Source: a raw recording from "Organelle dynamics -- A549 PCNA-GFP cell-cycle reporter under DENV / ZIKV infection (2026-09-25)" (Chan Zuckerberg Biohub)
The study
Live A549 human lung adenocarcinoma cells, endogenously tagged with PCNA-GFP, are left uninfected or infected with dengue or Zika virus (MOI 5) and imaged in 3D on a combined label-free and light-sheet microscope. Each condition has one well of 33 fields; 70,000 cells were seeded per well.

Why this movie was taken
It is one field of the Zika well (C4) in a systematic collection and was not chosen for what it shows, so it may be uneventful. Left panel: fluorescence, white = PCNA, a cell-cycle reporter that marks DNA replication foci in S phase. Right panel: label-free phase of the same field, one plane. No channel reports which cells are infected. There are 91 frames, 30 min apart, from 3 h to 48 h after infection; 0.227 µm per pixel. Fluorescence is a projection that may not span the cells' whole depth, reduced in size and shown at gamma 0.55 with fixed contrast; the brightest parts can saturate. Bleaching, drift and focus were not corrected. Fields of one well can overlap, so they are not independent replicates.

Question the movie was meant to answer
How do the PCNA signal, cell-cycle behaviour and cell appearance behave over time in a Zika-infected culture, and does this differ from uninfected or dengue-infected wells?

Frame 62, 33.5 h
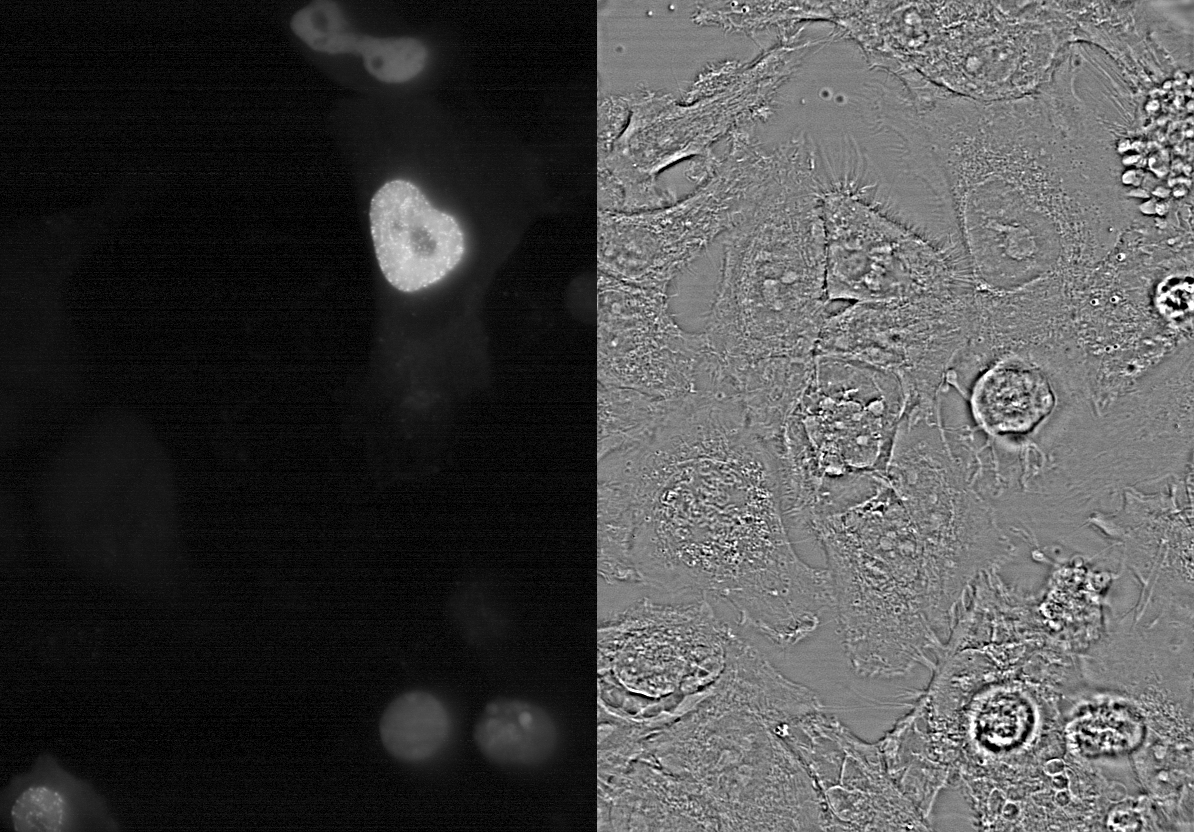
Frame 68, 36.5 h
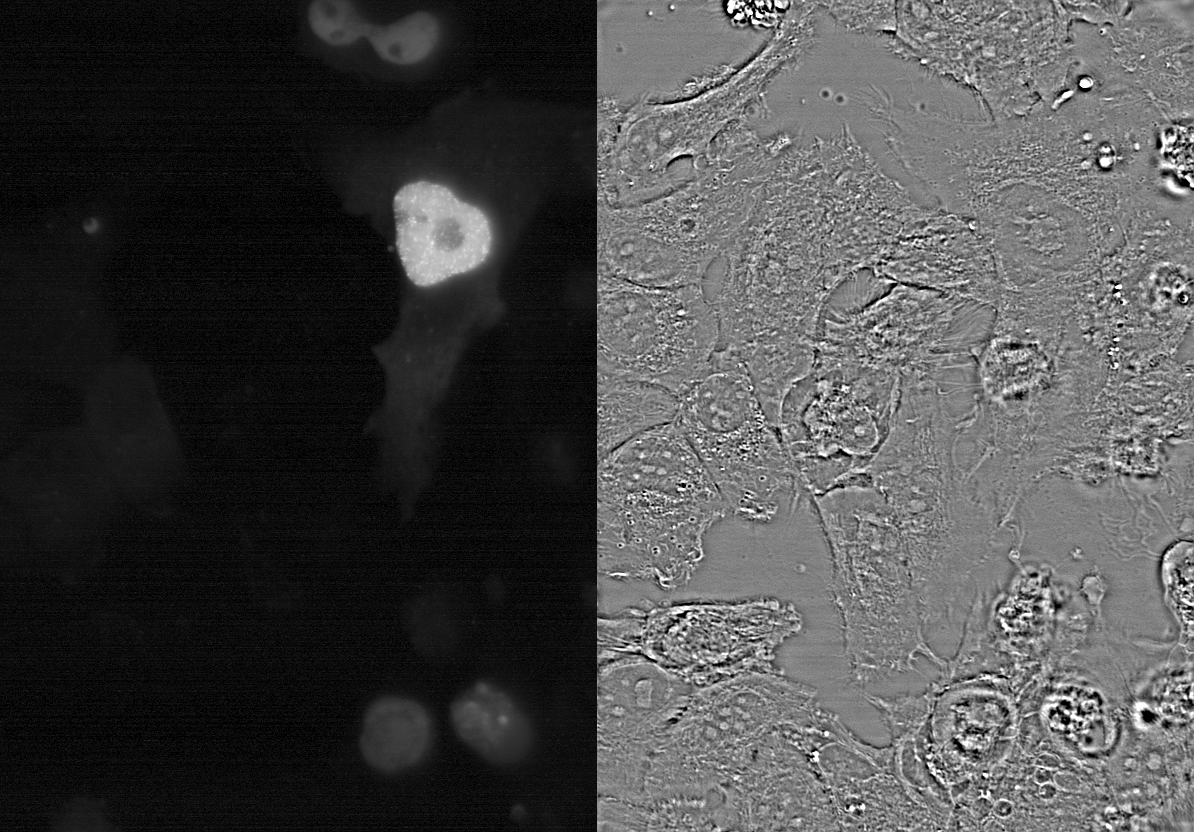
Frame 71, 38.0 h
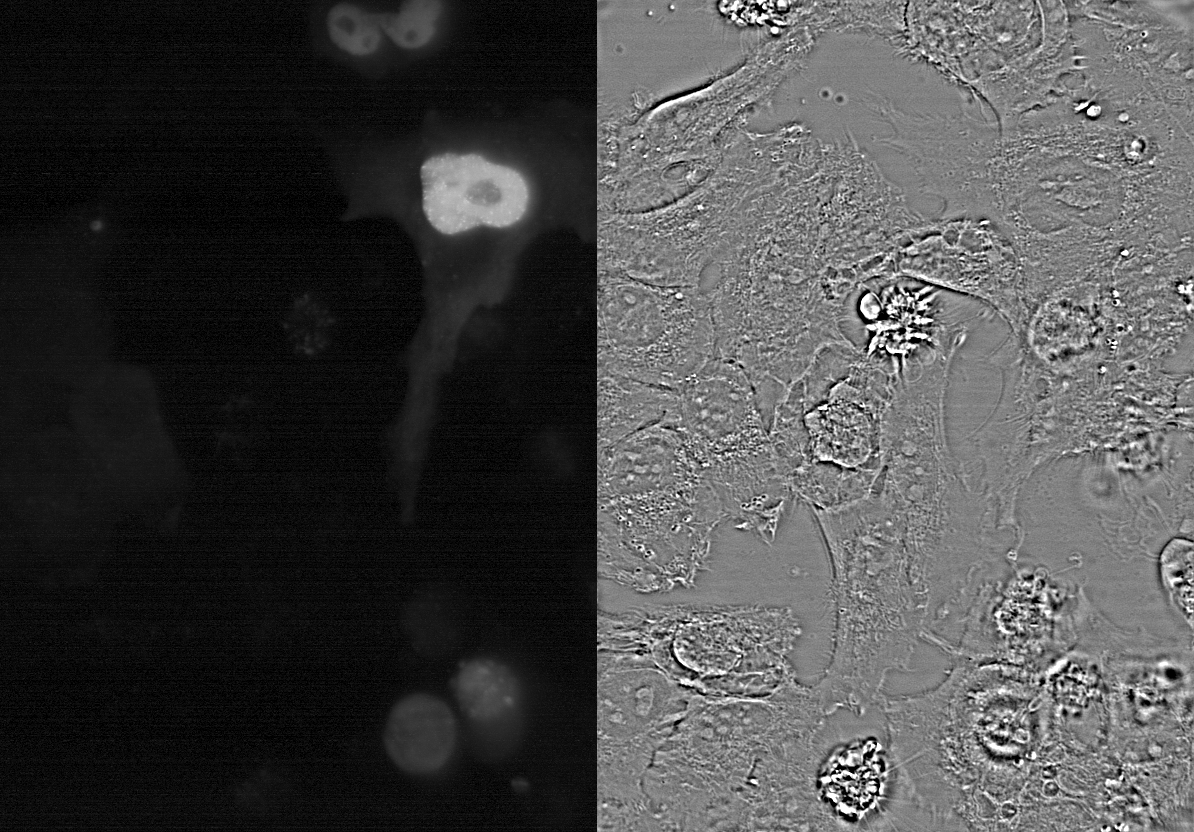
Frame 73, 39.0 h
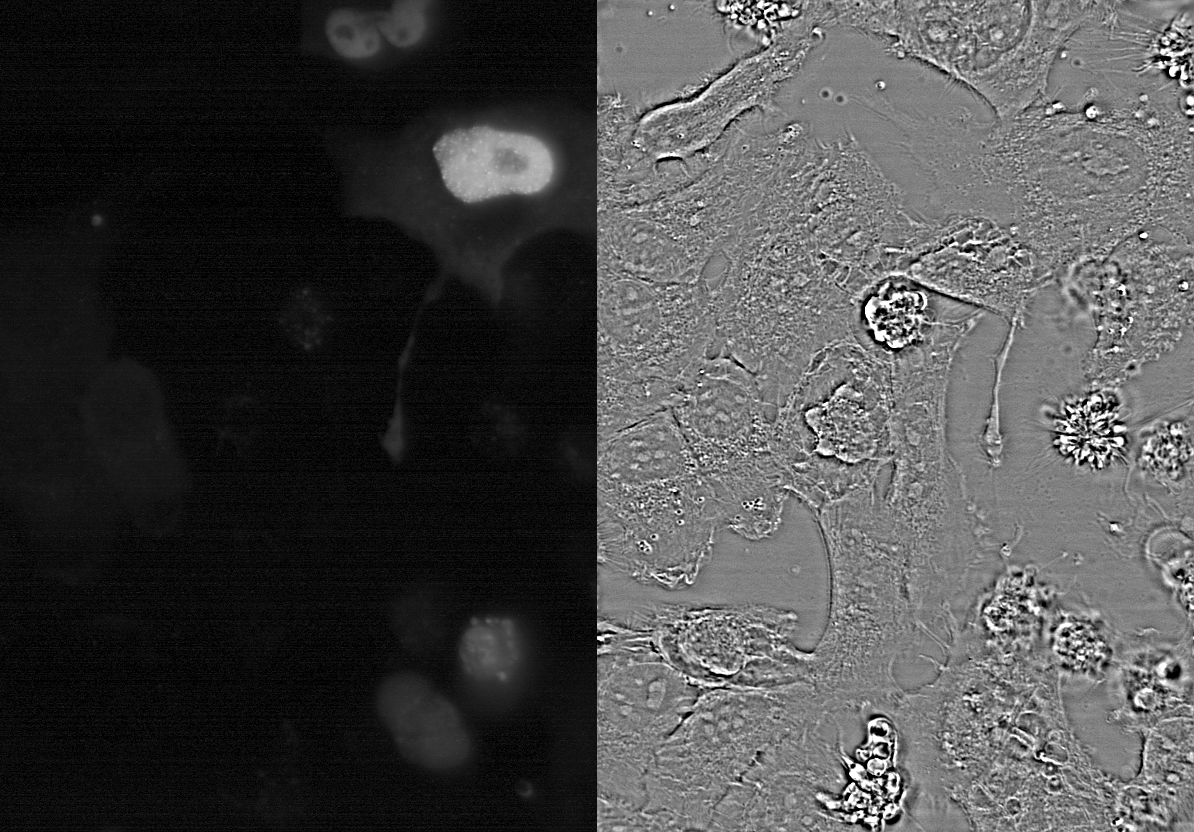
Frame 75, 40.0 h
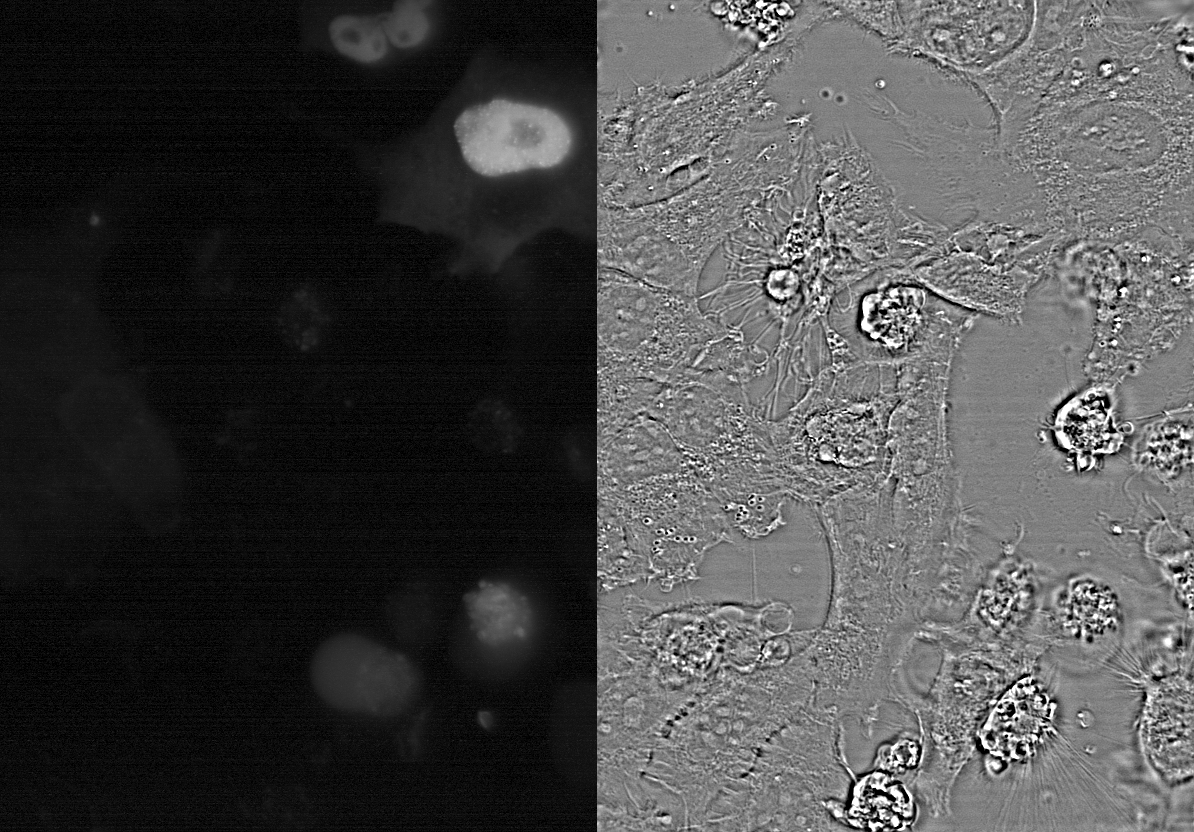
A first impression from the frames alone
Deaths seem to follow late mitoses: a second pair of probable sisters may both die within hours of division. Seen: the polygonal cell forms a plate and divides at 34-35 h. By 36.5 h two adjacent cells occupy its ground. The lower contracts and blebs at about 37 h; the upper pulls onto tethers by 41.5 h and collapses by 44 h. The labelled pair that divided at 20.5-21.5 h also both died (26 and 29.5 h). A lower-margin cell erupted at 37 h close to where a division ended at 35 h. Inference: infected cells may complete mitosis and then die because division exposes damage, or sisters may share infection load. This would explain how division continues while the population collapses. Counter-evidence: daughters near the left margin and left of centre appear to stay spread, and many dying cells were not seen to divide. Daughter identity is inferred from position.

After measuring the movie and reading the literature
Second dying sister pair was misidentified
In this Zika-exposed field one labelled pair of sister cells did die about 4-9 hours after division, but in the second supposed pair one of the two dead cells was an older neighbour, and across four fields only 3 of 21 traced daughters died within 10 hours of division, so division is not shown to trigger death.

The tests that would decide this claim (matched death hazard in divided and undivided cells, an infection marker, a block to mitotic entry) could not be run here. What follows is lineage reading and a small count.

The finding proposed that late divisions in a Zika-exposed A549 culture are followed by death of both daughters, with a second probable sister pair as key support. One of the two pairs holds up.

The labelled pair is real. A PCNA-positive cell rounds at 19 h, shows a metaphase plate and cleaves at 21-21.5 h. One daughter shrinks at 25.5-26.5 h and the other blebs at 29.5 h.

The second pair does not hold up. The polygonal cell forms a plate at 33.5-34 h and a new border appears along the old plate, so its daughters should lie upper left and lower right. The lower cell that erupts at 37 h was already there, with its own nucleus and border from about 22.5 h, and its body remains beneath the plate. The cell that collapses at 44 h can be a true daughter; its likely sister is vacuolated but attached at 48 h. The lower-margin eruption also arises from a cell already lying beside the dividing one.

Across four Zika fields of one well, 3 of 21 traced labelled daughters died within 10 h of division. Others died after 12 to 40 h or outlived the trace, and 3 of 4 labelled cells not seen to divide also died. No labelled death was seen in the sampled frames of two uninfected fields.

The evidence is not one-sided. None of 13 early-born daughters died within 10 h, but 3 of 8 late-born ones did, and 6 of 8 within about 16 h. In C4_0289 the four most recently divided daughters died before an undivided neighbour. Because late-born daughters are also late in infection, this fits a death clock overlaid on division, or a contribution from mitosis. I favour the first. One pair that died together about 18 h after division would fit shared load.

Death of progeny after division is already reported for Zika-infected neural progenitors (PMC5180086), and sister-correlated death modes for A549 under a toxin (PMC6039982). The record has no paper. Only the cell type is new.

One labelled daughter shows a PCNA-poor central disc for 7 h, but a second measure overlaps an uninfected pair and the disc may not be the nucleus. The archive's three-dimensional data and lineage store could settle both points.

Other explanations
1. Mitosis exposes damage and kills infected daughters. FOR: main pair dies 4-8 h after division, one polygonal daughter about 9 h; 6 of 8 late-born labelled daughters dead within about 16 h; progeny death is published in Zika-infected neural progenitors. AGAINST: delays of up to 40 h, 0 of 13 early-born daughters dead within 10 h, C4_0265 late pair alive at 16 h, deaths of undivided cells. About 25%, not excluded.
2. Sisters share infection load or state, giving correlated death. FOR: the C4_0289 pair born near frame 22 both die at about frame 58 though well separated. AGAINST: unequal sisters in main, in the other C4_0289 pairs and in C4_0253; neighbours die in the same window. About 35% that some such correlation exists; compatible with the best explanation.
3. Toxicity from light, crowding or culture rather than virus. FOR: high-contrast phase area also rises late in uninfected fields (35.6% and 61%, as high as or above several Zika fields). AGAINST: in both uninfected fields labelled cells keep dividing and none was seen to die in the sampled frames. About 10%.
4. Misassigned lineage: best reading for the lower cell of the second pair (about 90%) and for the lower-margin eruption (about 85%).

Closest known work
PMC5180086 (opened in passages), the nearest: Zika-infected human neural progenitors, H2B-mCherry live imaging 24-72 h, at least 500 mitoses per condition, with abnormal mitoses, death of progeny after division, and a bipolar division followed by interphase death (Fig. 6D by caption). Same: progeny die after division in a Zika culture. Different: neural progenitors, chromatin marker, quantified. What is left as new here: only that one labelled A549 pair did the same, with infection unmarked.
PMC6039982 (opened in passages): A549 sister cells under yessotoxin tend to die in the same way. Same: A549 sister correlation. Different: toxin, not virus.
PMC6299096 (abstract only): sister fates similar under cisplatin and not due to proximity.
PMC7354628 (abstract only): Zika and dengue protease alters nucleoporins; relevant only to the low nuclear PCNA side-observation.

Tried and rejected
Both second-pair deaths as daughters: rejected for the lower cell. Lower-margin eruption as daughter: unsupported. Phase-contrast area as a death counter: it also rises in uninfected fields, so it cannot separate infection from crowding. Several hand-placed discs in a check missed their target (C4_0289 frames 52 and 70; C4_0265 frame 84; C2_0135 frames 80-82) and were discarded; C4_0265 frames 62 and 67 gave 3.2 and 2.3, i.e. nuclear PCNA present after a late division, against the novel case. C4_0289 frames 56 and 62 gave 0.43 and 0.52, but there the bright area sampled as cytoplasm may be the nucleus. Percentile ratio: overlaps an uninfected pair, and its boxes can include neighbours. The C4_0253 pair born near frame 46 left the frame, so it is outside the 21. No hazard or sister-correlation statistics were possible.

